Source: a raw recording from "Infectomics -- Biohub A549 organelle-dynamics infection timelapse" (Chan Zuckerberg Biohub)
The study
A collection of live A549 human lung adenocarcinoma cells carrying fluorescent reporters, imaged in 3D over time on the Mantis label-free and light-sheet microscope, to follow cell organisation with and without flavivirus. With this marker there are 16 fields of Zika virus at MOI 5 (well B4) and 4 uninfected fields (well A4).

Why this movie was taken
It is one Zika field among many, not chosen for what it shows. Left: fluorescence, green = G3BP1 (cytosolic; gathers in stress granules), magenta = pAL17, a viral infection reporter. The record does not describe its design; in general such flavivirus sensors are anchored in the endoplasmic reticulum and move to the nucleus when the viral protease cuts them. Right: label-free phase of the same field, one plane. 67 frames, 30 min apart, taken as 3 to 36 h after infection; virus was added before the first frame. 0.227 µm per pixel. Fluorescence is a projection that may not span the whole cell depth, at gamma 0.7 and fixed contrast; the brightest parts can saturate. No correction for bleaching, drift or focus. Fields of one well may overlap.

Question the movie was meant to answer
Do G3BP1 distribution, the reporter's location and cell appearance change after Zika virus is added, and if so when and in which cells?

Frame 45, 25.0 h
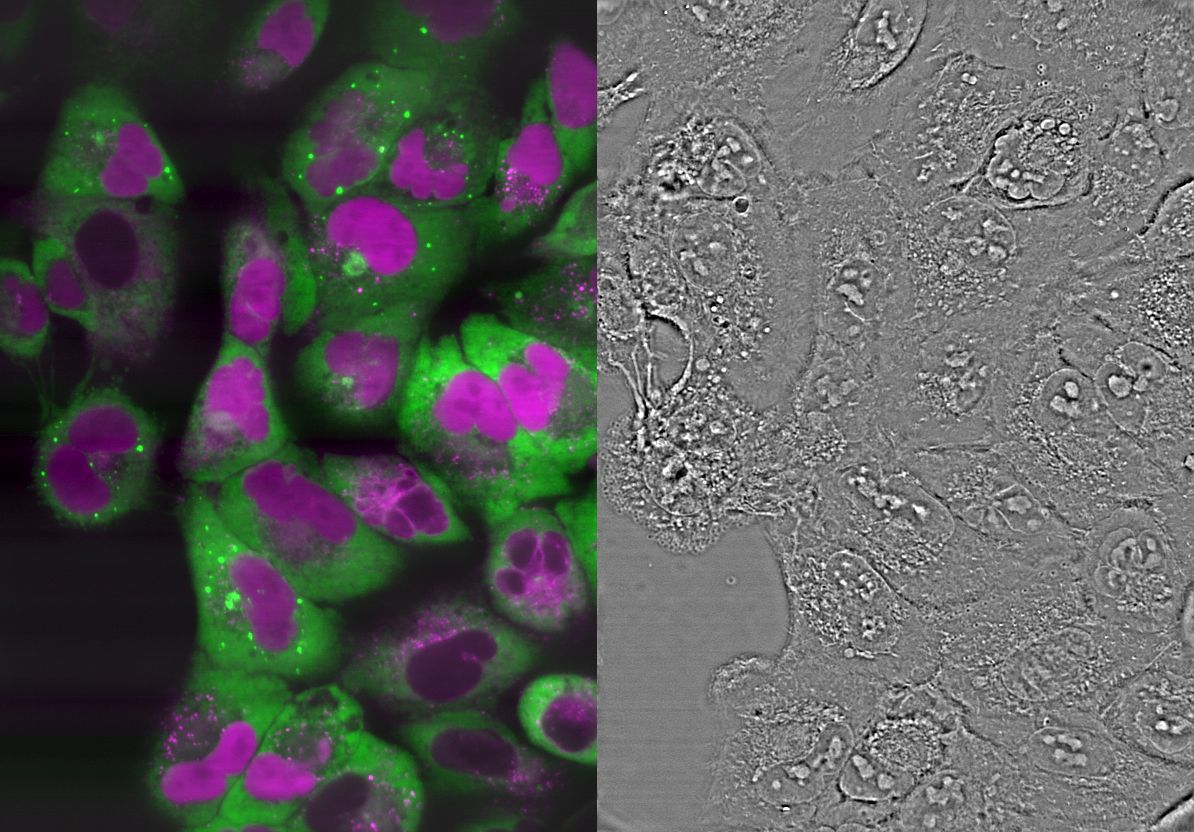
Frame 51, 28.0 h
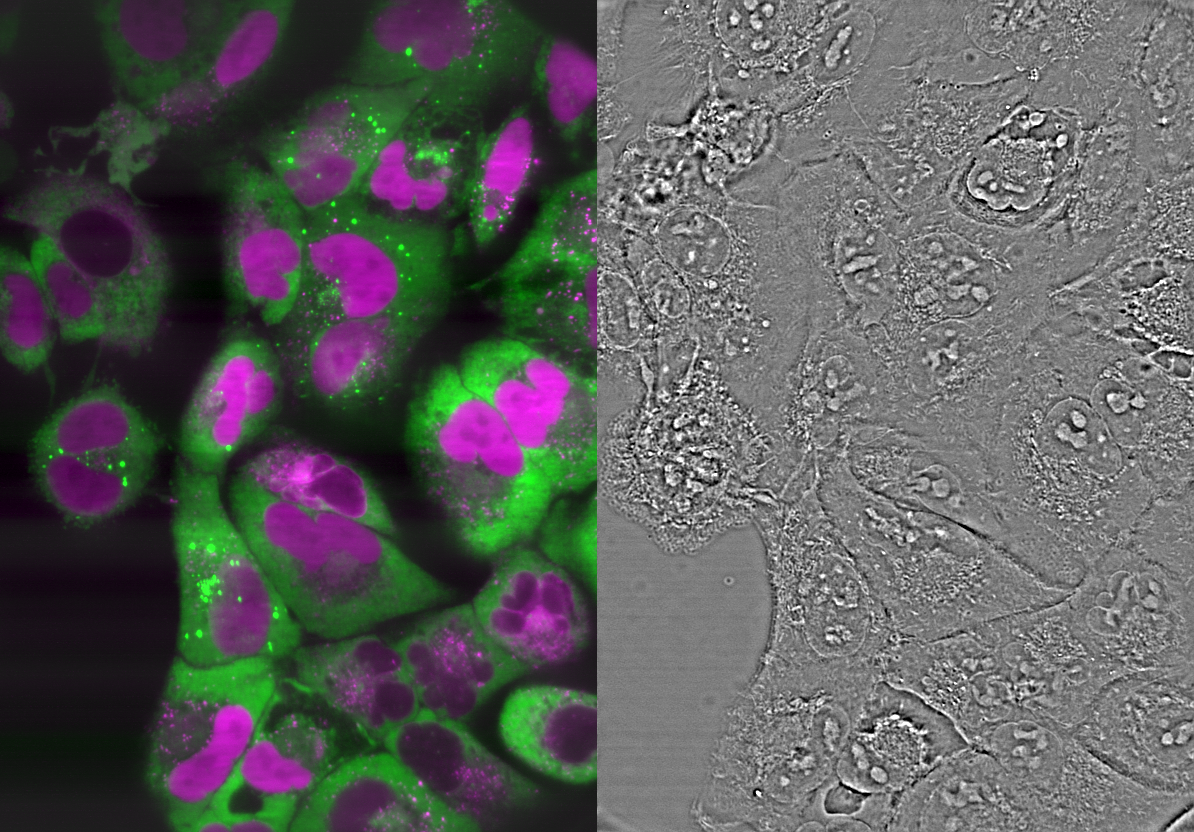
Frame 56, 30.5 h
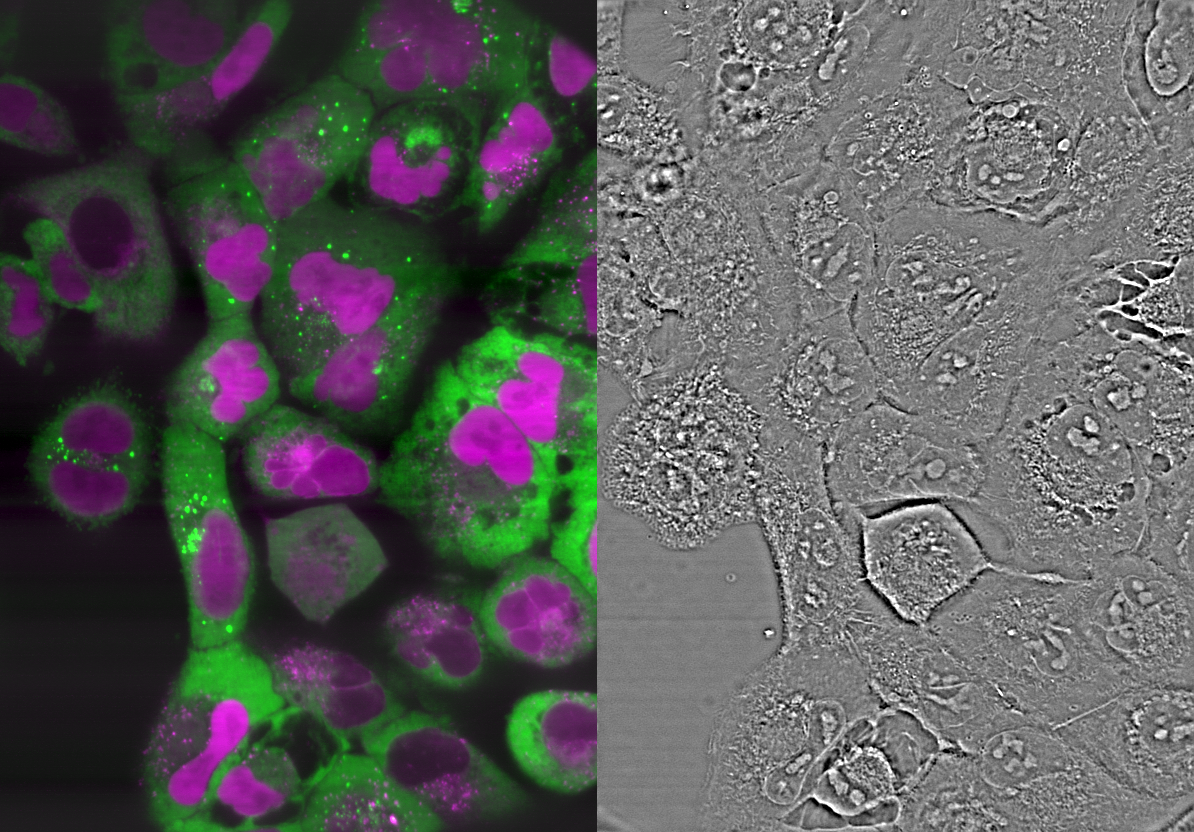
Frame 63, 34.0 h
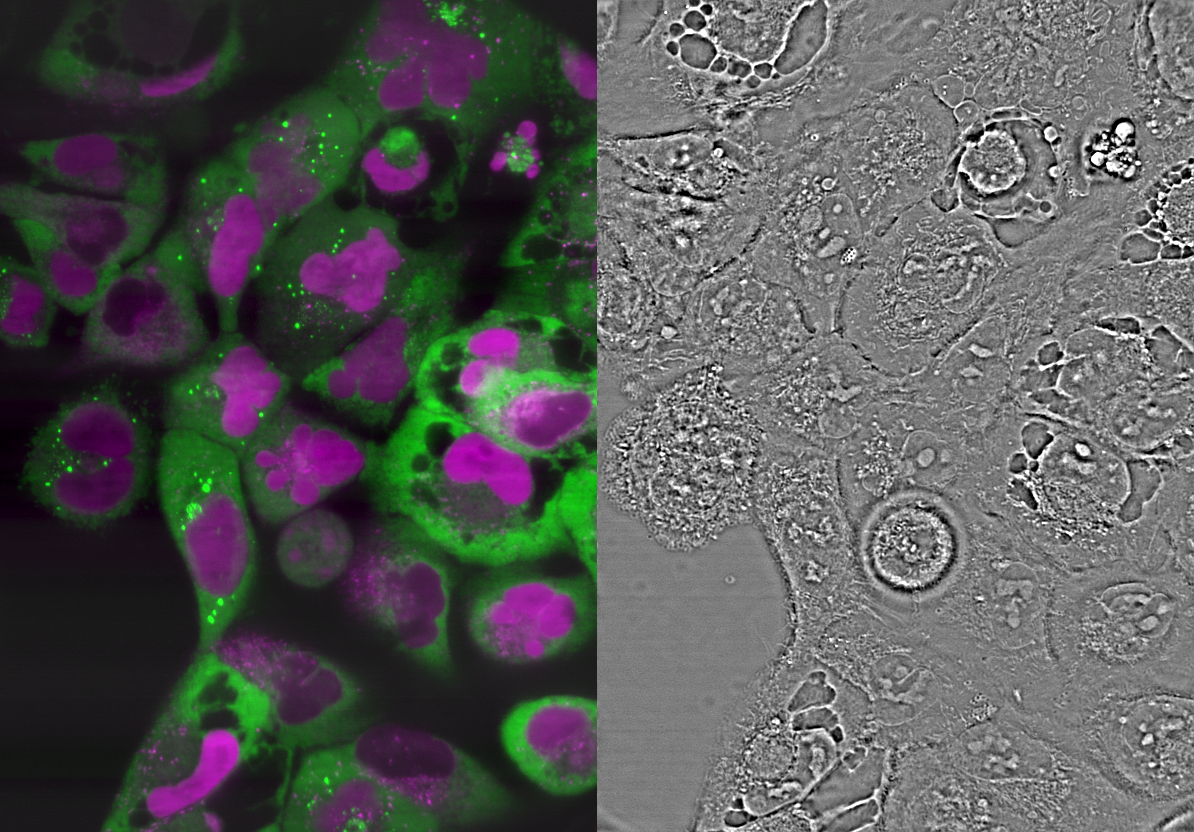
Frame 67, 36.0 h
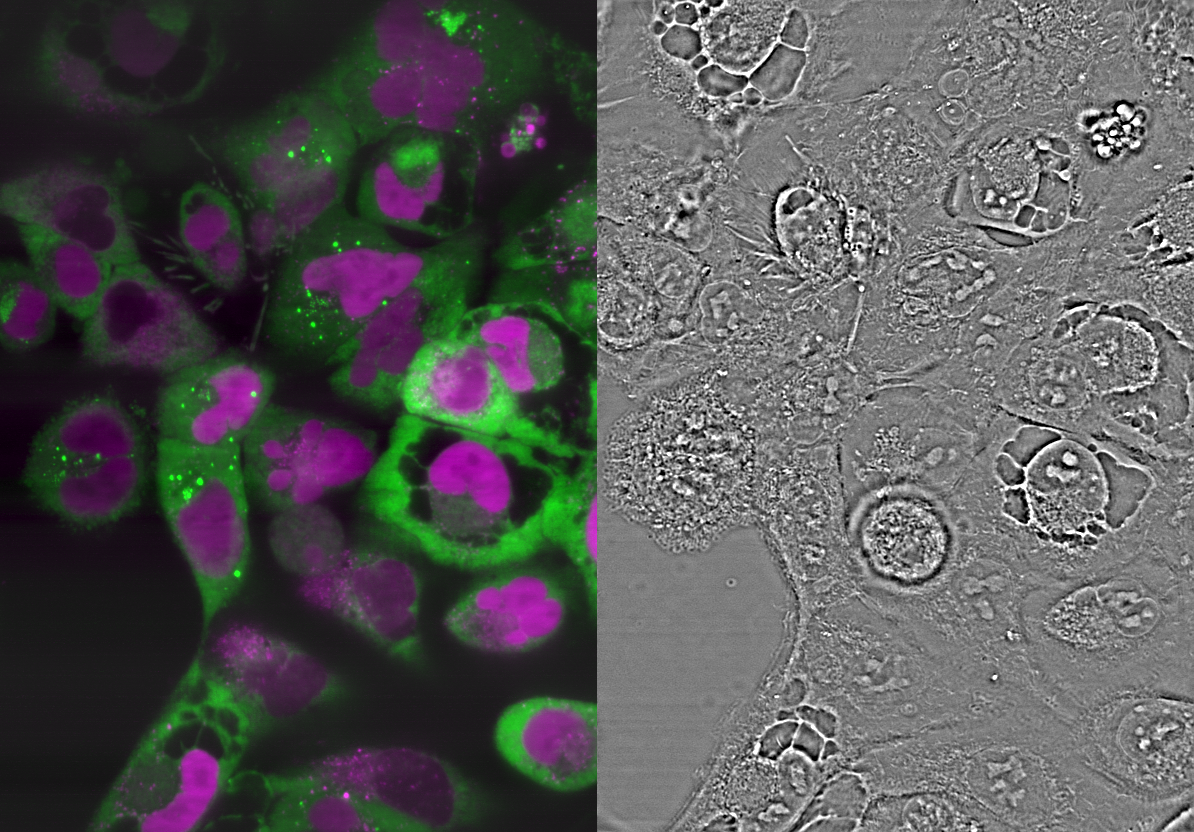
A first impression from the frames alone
One interphase nucleus empties its pAL17 into the cytoplasm twice, about 3 h apart, and refills each time. Seen: at 30.0 h and again at 33.0 h the brightly filled nucleus goes dim while its cytoplasm gains diffuse pAL17. It is filled again by 30.5 h and by 34.0 h, without rounding, a chromosome plate or division. At both times the cell also looks wider, with a smooth dome-like edge and weaker G3BP1, while its G3BP1 puncta persist. Afterwards the nucleus is irregular, with a bulge at about 31 h. Known: envelope rupture and repair mixes nuclear and cytosolic proteins within minutes to hours, and compression promotes it. Inference: the envelope ruptures repeatedly, perhaps when the cell flattens or when the perinuclear zone indents the nucleus. A reversible block of nuclear import is the main alternative. Either way, a cleavage reporter can read falsely negative for a time in an infected cell.

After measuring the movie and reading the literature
A Zika-exposed cell's nucleus empties and refills twice
In one lung cell from a Zika-infected culture the nucleus twice lost its fluorescent infection marker to the cell body and took it back, while a protein normally kept outside appeared in it, most likely because the nuclear envelope broke and resealed; a neighbouring nucleus emptied once, and no further case was confirmed in three other infected fields.

Four tests this claim would ideally have could not be run: reporter conservation over the full depth, a marker of the rupture site, finer time steps, and a rate in uninfected cells.

What is seen: a flat, non-dividing cell whose nucleus is filled with a protease-released, nucleus-seeking reporter loses it twice. Nuclear pAL17 falls fourfold at 30.0 h, to about the cytoplasmic level, while the cytoplasm brightens threefold; half an hour later the nucleus is full again. It happens again at 33.0 h, with a recovery of about 1.5 h. The nucleus directly below empties once at 24.5 h, less completely. That makes three events in two nuclei, so the first reader's 'one nucleus' needs amending.

The first reader left rupture and paused import open. In both target events G3BP1 rises inside the nuclear area in the same frame, from about 0.1 to 0.4 and from 0.34 to 0.6 of the cytoplasmic level, and stays raised after the reporter returns. Returning import cargo with a stranded large protein is an established rupture readout (PMC10933478). Nucleoli persist and there is no rounding, so it is not mitosis. I put rupture with resealing at about 88% for the target and 70% for the neighbour.

What counts against: the neighbour shows no G3BP1 entry at its dip. G3BP1 steps alone also occur without reporter loss, including in uninfected nuclei, so only the coincidence is informative. About a quarter of the projected reporter is missing at each emptying, and after the second event the total reaches only 84% of its earlier value. Loss of depth in the projection cannot explain the brightened cytoplasm, but a thinner nucleus under more cytoplasm could raise apparent nuclear G3BP1. The dome-like widening was not confirmed.

The cause is untested. The nucleus is indented by a G3BP1-spotted zone beforehand and lobed after the first event. Zika and dengue alter the nuclear pores and envelope (PMC7354628), so a viral contribution is possible. But three other Zika fields gave no confirmed case, with a detector that finds only two of the three known events, and uninfected nuclei hold no free reporter to lose.

Repeated interphase rupture is known in cancer cells (PMC8657813; PMC10933478). New here is the setting: a Zika-exposed cell with a protease reporter (design like PMC9640912) that briefly reads negative. The next test is nuclear reporter loss scored together with G3BP1 entry and a BAF or cGAS marker, at minute intervals, in infected and uninfected cells carrying a constitutive nuclear reporter.

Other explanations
1. Reversible block of nuclear import (about 6%). For: reporter leaves and returns. Against: does not predict a G3BP1 rise in the same frame in 2 of 2 target events, nor near-complete emptying and refill within 30 min. For the neighbour, which lacks G3BP1 entry, it is more open (about 20%).

2. Pore leakage, for example from nucleoporin cleavage (about 4%). For: Zika NS2B3 alters TPR, Nup153 and Nup98 (PMC7354628); nuclear G3BP1 stays raised. Against: pAL17 is re-concentrated fully within 0.5 h after event 1.

3. Mitosis or slippage (about 1% for the target). For: division gives the same dip and explains several hits elsewhere. Against: nucleoli persist, flat cell, no plate or daughters.

4. Projection or focus artefact (about 1% for the reporter events). Leaving the projected depth would dim the nucleus but would not brighten this cell's cytoplasm threefold. Neighbouring nuclei look unchanged (by eye); frame shift is about 4 px or less. For G3BP1 it is a more serious rival: a thinner nucleus with more cytoplasm above it in the projection would look greener without any entry. The timing argues against this but does not exclude it.

5. Cause, given rupture: ordinary A549 fragility, crowding, light dose or infection. Not separable.

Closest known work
NEAREST: PMC10933478 (opened, passages read). Same: interphase rupture read by an import reporter that recovers and a large cytosolic protein that stays in the nucleus. Differs: U2OS with lamin B1 knockdown, no virus. Left as new here: only the setting, a Zika-exposed A549 cell, with a protease reporter and G3BP1 serving as the two markers.

PMC8657813 (opened, passages). Same: transient interphase rupture with NLS reporter spilling and re-accumulating. Differs: HT1080, no virus, BROX.

PMC9640912 (opened, passages). Same: ER-anchored NLS reporter cut by flavivirus protease, filmed live. Differs: dengue in U2OS; passages read do not mention emptying or rupture.

PMC7354628 (opened, passages). Same: Zika and dengue alter envelope and pores; cites kidney-shaped nuclei with NS3 in the concavity. Differs: fixed Huh-7, no live rupture and repair.

PMC8725468 (abstract only): envelope ruptures and reforms under TGF-beta; no virus.

PMC9305274 (abstract only): review listing nuclear rupture under SARS-CoV-2.

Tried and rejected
- First summed-signal pass: merged two touching nuclei; its areas and totals were discarded in favour of a check.
- Reporter-dip detector, six movies: 32 hits, finds both target events, misses the neighbour's. In other Zika fields 10 of 13 hits were viewed: mitosis, cell death, a defocused frame or mis-tracking. B4_001001 frame 32 is a mitosis; B4_003002 frame 47, at the field edge, is probably one but not certain.
- First G3BP1-hole detector: missed the target, discarded.
- Second G3BP1-step detector: finds event 1, misses event 2. Hits: main 10, other Zika 22, 14, 14, uninfected 5, 15. Viewed examples include tracking errors and nuclei that lighten without losing reporter, in uninfected cells too. It is not specific, gives no rate, and not every hit was viewed.
- B4_000000 frame 43: reporter spread for several frames with rounding and a plate-like band, read as division.
- One uninfected field viewed at eight times in green showed no obvious long-lasting G3BP1-filled interphase nucleus: weak negative.

